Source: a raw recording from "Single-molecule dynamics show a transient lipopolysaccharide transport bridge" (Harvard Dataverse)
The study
The authors image bacteria (inferred to be live Escherichia coli) with one dye-labelled subunit of the LPS transport machine (LptA, B, C, D or E), which carries LPS from the inner to the outer membrane. They follow spot movement and spot lifetimes under several conditions.

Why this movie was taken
It is one of several recordings of labelled LptB made with or without an LPS-synthesis (LpxC) inhibitor; this one is treated (inferred from the file name; compound, dose and duration unknown). Grey is LptB, the cytoplasmic ATPase of the inner-membrane complex; tag and dye are unknown. TIRF lights only the side of each cell next to the coverslip, and cell outlines are not shown. Single panel: the first 150 of 400 frames, 0.50 s apart (0 to 74.8 s), with no stimulus during filming. It is a spot-rich 30.7 µm crop, 0.080 µm per pixel, smoothed and background-subtracted, with its own fixed contrast and no bleach or drift correction. Brightness and spot counts cannot be compared between movies. Spots can also vanish by bleaching, blinking or leaving the lit zone; some may be dye on the glass.

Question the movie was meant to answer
How long do labelled LptB spots persist, and do they stay in place or move, when LPS synthesis is inhibited, compared with untreated cells?

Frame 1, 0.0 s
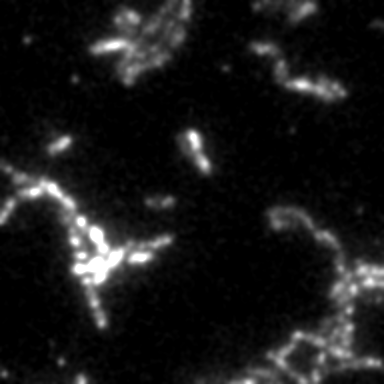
LptB is the cytoplasmic ATPase of the LPS export machine. From other work, two LptB subunits join LptF and LptG in the inner membrane and use ATP to pull LPS out of that membrane, passing it through LptC and a periplasmic bridge of LptA to LptD/E in the outer membrane. LpxC catalyses the first committed step of LPS synthesis, so inhibiting it should starve the machine of cargo. In other E. coli, LpxC inhibition led to breakdown of LptA and LptD, suggesting that bridges come apart without cargo (PMC8727689). LptB spots that persist in place would suggest complexes anchored, perhaps by bridges; wandering spots would suggest complexes free to diffuse in the inner membrane.

At the start, labelled LptB is plentiful in cells lying singly, in chains and in packed clusters. Isolated rod-like patches about 2 µm long, and one pair of rods nearly 4 µm long, fit single and dividing cells. Along the chains LptB forms beads over a more continuous signal, consistent with many complexes spread around the envelope, some too close to resolve. Label is much stronger at the crowded junction of chains, where overlapping cells, uneven labelling or contact with the glass could all contribute, so it need not mean more transporters per cell. A few faint lone dots away from cells are probably dye on the glass. One frame cannot show whether any LptB is moving, bridged or transporting LPS.

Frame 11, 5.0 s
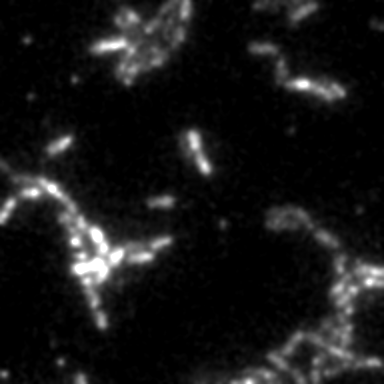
Within stationary cells, much of the LptB changes place over seconds, which fits inner-membrane complexes (or unbound cytoplasmic LptB) diffusing along the cell. The small isolated cell in mid-field starts with LptB in two separate dots, then mostly toward one end, and by 5 s along its roughly 2 µm length. Beside the junction, a compact LptB patch weakens and spreads into a rod, and in the looped chains beads give way to smoother lines. Cell positions and several lone dots hold steady, so drift or defocus is unlikely to explain this.

Not all LptB behaves alike. One bead near the top of the junction weakens by 1.5 s but returns close to the same place by 3 s, so movement, blinking or chance overlap fits better than bleaching, whereas neighbouring spots there persist for all 5 s. Those could be bridged complexes, but crowding, stuck molecules or places where cells touch or overlap could also hold a bright spot. With LPS synthesis presumably inhibited, many mobile complexes would fit transporters lacking stable bridges, though only untreated cells can test this.

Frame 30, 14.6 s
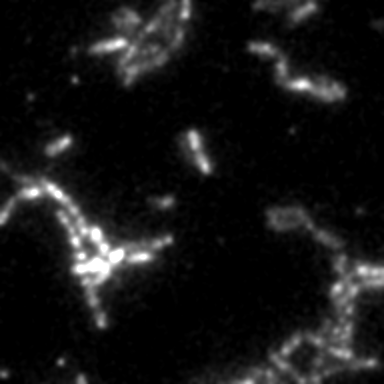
LptB keeps redistributing within cells that stay put, while a subset holds position for at least 10 s. On the upper side of the junction, two bright LptB patches about 1.4 µm apart become bridged into a continuous rod from about 8 to 11.5 s, then separate again by 13 s. That reversal fits LptB diffusing through the gap and away, rather than bleaching alone. In the small mid-field cell, LptB signal shrinks back toward one end, and in the nearby arm a smooth rod breaks into dots.

By contrast, beads along the junction's inner edge and a bright focus in the upper-right chain remain throughout. These are candidates for bridged complexes, though each may be several molecules exchanging at one site. If LPS synthesis is blocked, such persistence would mean that at least some LptB confinement does not need fresh cargo.

Two lone dots off the cells vanish without moving, one by 6.5 s and another after 13 s, so dye loss alone can end a spot and shorten its apparent lifetime.

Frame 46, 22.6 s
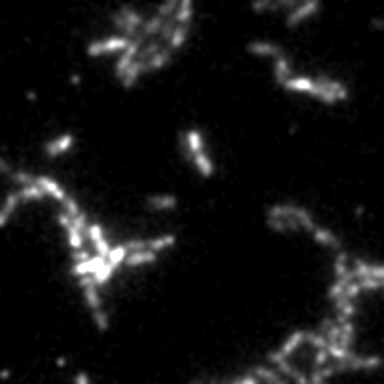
LptB keeps exchanging along cells that do not move, so the mixture of mobile and held signal continues. At the upper side of the junction, the two patches merge again by about 17 s and stay largely joined to 22.6 s. Repeated joining and separating suggests that LptB diffuses back and forth within one envelope, or that unresolved molecules overlap by chance. In the adjacent arm, an elongated patch gathers into a shorter spot near 18.6 s, then spreads into a dimmer rod by 20 s. LptB in the small mid-field cell again extends along its length, which dye loss alone would not produce.

One inner-edge bead and the upper-right focus hold position throughout. The bead just below flickers, weakest near 16.6 s, and is somewhat dimmer by 22.6 s, but it too stays in place. Signal at some sites therefore lasts about 20 s, through bridges, crowding, aggregation or the way neighbouring cells lie against one another. It does not show that single molecules stay that long, because incoming LptB could replace those leaving.

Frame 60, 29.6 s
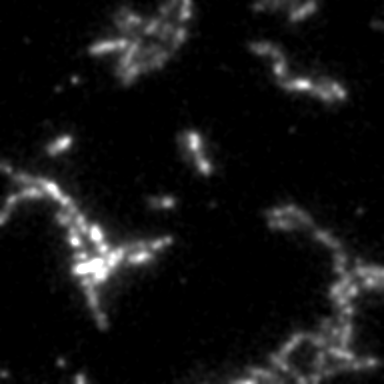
LptB keeps exchanging between diffuse and concentrated states inside cells that stay put. Beside the junction, a compact LptB patch breaks up near 25.6 s, is compact again at about 27.5 s, then weakens and stretches into a dimmer rod by 29.6 s. In the lower strand of the adjoining arm, LptB is spread at 23 s and more concentrated by 29.6 s. LptB could have passed between them only if they share one cell, which cannot be seen here; independent redistribution is equally plausible. In the small mid-field cell, LptB concentrates near one end at 25 s, spreads by 27 s and is back at that end from about 28 s. This fits diffusion with brief trapping, or chance overlap of a few molecules.

The inner-edge bead and the upper-right focus still hold position, extending site-level persistence to nearly 30 s, although the upper-right focus dims somewhat, perhaps through dye loss, exchange or a change in its height in the lit zone. Off the cells, one lone dot disappears by 29.6 s and another appears around 25 s, so blinking or new attachment to the glass can also begin a spot.

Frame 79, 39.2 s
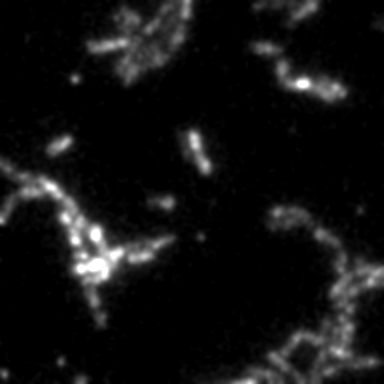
LptB keeps forming and dissolving local concentrations in cells that stay put, and the interval shows both steps. On the inner strand above the junction, LptB is diffuse at 29.6 s but forms a distinct bead by 36 s that lasts to 39.2 s. A bead on the neighbouring strand brightens near 32.6 s and fades within about 2 s. In the adjoining arm, the compact lower patch holds until about 34 s, then spreads into a dimmer rod. This range of dwell times fits diffusing LptB held briefly or longer, by bridging, crowding or chance overlap.

The older inner-edge bead persists, extending site-level persistence to nearly 40 s. The upper-right focus also stays, but its signal swings by about a quarter within a second or so, weak at 35.6 and 38.2 s and bright at 36.6 and 39.2 s. LptB farther along the same chain end brightens and dims in step with it. Exchange between the two places would instead make one gain as the other loses, so this end of the chain is probably shifting slightly in the lit zone. Off the cells, a fixed lone dot becomes roughly half as bright again, so a lasting site can brighten without any cell involved. If synthesis is blocked, new foci can still form without fresh LPS.

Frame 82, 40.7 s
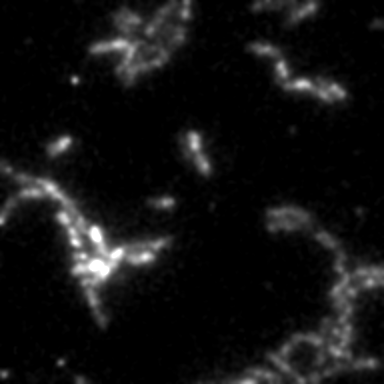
LptB signal falls at several sites within 1.5 s, while the cells stay put. The upper-right focus, round and bright at 39.2 s, loses about a quarter of its signal and looks stretched along its chain by 40.7 s. LptB next to it on the outer side dims at the same time instead of gaining, so spreading outward does not account for the loss; movement of that chain end within the lit zone, or blinking, fits better. LptB signal does rise at the chain's bend about 2 µm away, but the bend has not mirrored the focus before, so passage between them is only a possibility.

At the junction, the bead at its outer edge weakens, yet the inner-strand focus and older inner-edge bead remain, though the latter dims. In the arm, LptB in the lower patch gathers toward its outer end. Rapid rearrangement beside longer retention still fits mobile LptB with some confined sites; bridging remains unproven. Off the cells, a lone dot near the arm shows at 39.2 s and is gone by 40.2 s, a visit of about a second that fits a molecule touching the glass or blinking.

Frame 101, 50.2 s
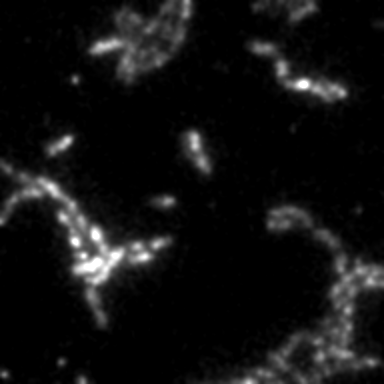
LptB remains mobile in cells that stay put, while the longest-lived sites keep their place and flicker. The upper-right focus is bright at 42 s, weak at 42.7 s, bright at 44.2 s, weak again near 45.7 s, and compact and bright by 50.2 s. LptB along the neighbouring chain end rises and falls with it, and most swings take a second or so. The site clearly lasts, but a shared rise and fall points to that chain end moving within the lit zone more than to LptB emptying from the site and refilling it.

At the junction, LptB in the dense core spreads sideways into a band. In the arm, the lower patch compacts by about 47 s, then weakens and broadens within 1.5 s, while the smoother upper strand resolves into separate dots. Where the two chains meet, a focus forms near 47 s and has spread by 50.2 s, fitting brief confinement or chance overlap of diffusing LptB.

The older inner-edge bead persists, extending site-level persistence to nearly 50 s. Bridges, crowding, aggregation or cell contact could produce it; site persistence still overstates how long any one LptB molecule need stay.

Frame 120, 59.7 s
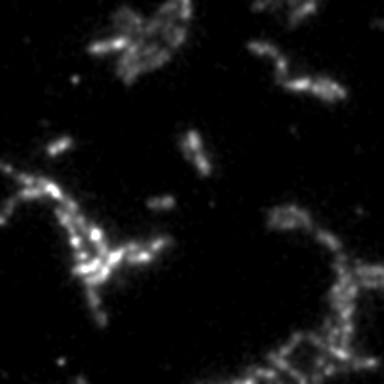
LptB dims at some concentrated sites while others stay occupied, with the cells still in place. The upper-right focus loses about a quarter of its signal between 53 and 59 s and looks stretched along the chain by 59.7 s. LptB beside it hardly rises and the far end of the chain dims too, so loss from the lit zone or of dye explains this at least as well as spreading. In the small mid-field cell, LptB goes from one-sided to faint and more even near 55 s, then lies toward both ends at 59.7 s. This fits diffusion along the envelope, with dye loss or exit from the lit zone perhaps contributing to the fainter phase.

At the junction, LptB's dense core dims by roughly a tenth and resolves into narrower strands, which gradual dye loss could bring about by itself. On the junction's upper side, an elongated patch contracts into a round focus, a real local gathering or the loss of its outer part.

The older inner-edge bead persists, extending site-level persistence to nearly 60 s. Off the cells, one lone dot that has been present from the start goes out in a single step at about 59 s while two others stay fixed. Glass-bound dye can thus last a minute and mimic long-lived, immobile LptB.

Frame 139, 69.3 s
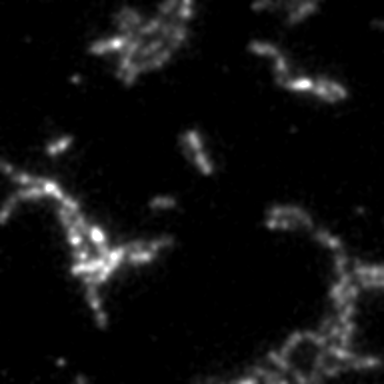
LptB signal recovers at a familiar site while draining from others, and the cells stay in place. The upper-right focus, stretched at 59.7 s, is compact again near 64 s and bright at 69.3 s. This slower recovery is only weakly shared by the rest of the chain end, so return of LptB to a lasting site is possible, though movement relative to the lit zone is not excluded. In the arm, LptB at the upper strand's outer end holds until about 64 s, drops by about 40% by 66.5 s and does not come back, while the lower patch evens out from a peak into a short rod. Dye loss or departure could explain the first, but spreading better fits the second.

The round focus on the junction's upper side lasts the whole interval, and the older inner-edge bead extends site-level persistence to nearly 70 s. In the small mid-field cell, LptB gathers into one spot near 66–68 s, then spreads again.

At the free end of the looped chain, LptB lies in two parallel lines about 1 µm apart, clear at 69.3 s and a lasting arrangement. LptB along the two edges of one cell would produce this, as an envelope protein should, but so would two cells side by side or a chain folded back on itself.

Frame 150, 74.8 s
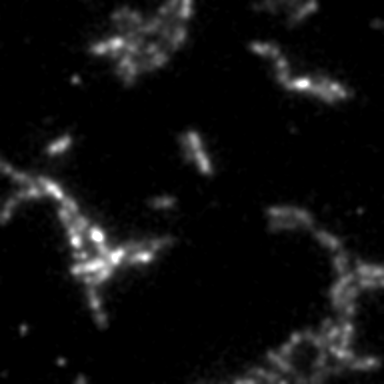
LptB remains mobile along the envelope while a few sites stay occupied to the end of this recording, in cells that have not moved. At the bend above the junction, a compact LptB bead weakens as a second spot just along the strand brightens, leaving a short streak by 70.3 s that stays, fitting local spreading. In the arm, LptB in the lower patch gathers by 72.8 s, evens out at 73.8 s and peaks toward the outer end at 74.8 s, so these concentrations can form and dissolve within about a second.

The round focus on the junction's upper side, the upper-right focus and two inner-edge beads all persist, the beads for nearly 75 s. Moving and stationary LptB signal therefore coexist under presumed LpxC inhibition, but a steady bead can be a held complex, a site that LptB keeps refilling, or simply a place where cells touch or overlap.

A lone dot appears off the cells at 74.8 s, probably new attachment to the glass or recovery from blinking, while another has stayed lit in one place for the entire recording.

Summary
LptB powers LPS export. From other work, two LptB subunits with LptF and LptG use ATP to extract LPS from the inner membrane and pass it through LptC and LptA bridges to LptD/E. Blocking LpxC should reduce their cargo, and in other E. coli it led to loss of LptA and LptD, as if bridges came apart (PMC8727689). Here LptB signal shifted within cells that stayed put, but mostly as modest changes on a steady pattern spread along each cell. In the small mid-field cell LptB lay as two dots at 0 s, was one-sided at 39.2 s and lay toward both ends at 59.7 s, consistent with diffusion along the envelope. Beside the junction, LptB patches gathered and spread, sometimes within about a second. Other sites stayed bright: two inner-edge beads lasted from 0 to 74.8 s, and the upper-right focus stayed in place but flickered. Bridging, crowding, aggregation or cell overlap could explain the steady sites; LPS transport itself was not visible.

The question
This movie answers the question partly. Under presumed LpxC inhibition, some local LptB concentrations lasted only a second or two (32.6 s; 72.8 to 74.8 s), others tens of seconds, and the inner-edge beads through the end of the clip. The small mid-field cell (0, 39.2, 59.7 s) and the arm show movement; the inner-edge beads (0, 39.2, 74.8 s) show signal that stays in place. These are lifetimes of bright sites, not of single molecules, because LptB is too dense to follow individually and can be replaced. Total cell signal fell by about 30%, so dye loss also shortens lifetimes, and one dot on the glass stayed lit for all 75 s.

Untreated recordings from the same dataset look different. In two of them LptB stands out as discrete spots that come and go over seconds, and signal at a typical point varies by 29–44% of its mean. In this movie it varies by 13–19%, and in three other treated recordings by 12–23%, with LptB smoother along the cells. That fits inhibition releasing LptB from short-lived anchored spots into a mobile pool that blurs together. Denser labelling in the treated cells would also smooth the signal, so single-molecule labelling is needed to decide.

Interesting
The upper-right focus holds its place, but its signal swings by about a quarter, often within a second, and LptB farther along that chain end usually swings with it. That chain also kept roughly its starting signal while most other cells lost 25–47%. A chain end moving or settling in the lit zone could explain both; fresh LptB arriving from the unlit side is another possibility. I am confident of the shared swings, less so of the cause; a membrane dye in a second colour would show whether the cell itself moves.

The longer isolated pair of LptB rods, nearly 4 µm end to end, keeps a dimmer waist for the whole recording, at about 60–70% of the dimmer half. It could be a dividing cell whose septum limits LptB passage, or two touching cells. My confidence is low; a membrane stain with FtsZ labelling, then bleaching one half, would distinguish these.

Many labelled cells lie in chains, loops and clusters. Incomplete separation or simple adhesion could cause this. Lines and clusters also occur in the untreated recordings, so the inhibitor is probably not needed for them. Phase-contrast and membrane imaging before and after treatment would test whether it makes them more common.

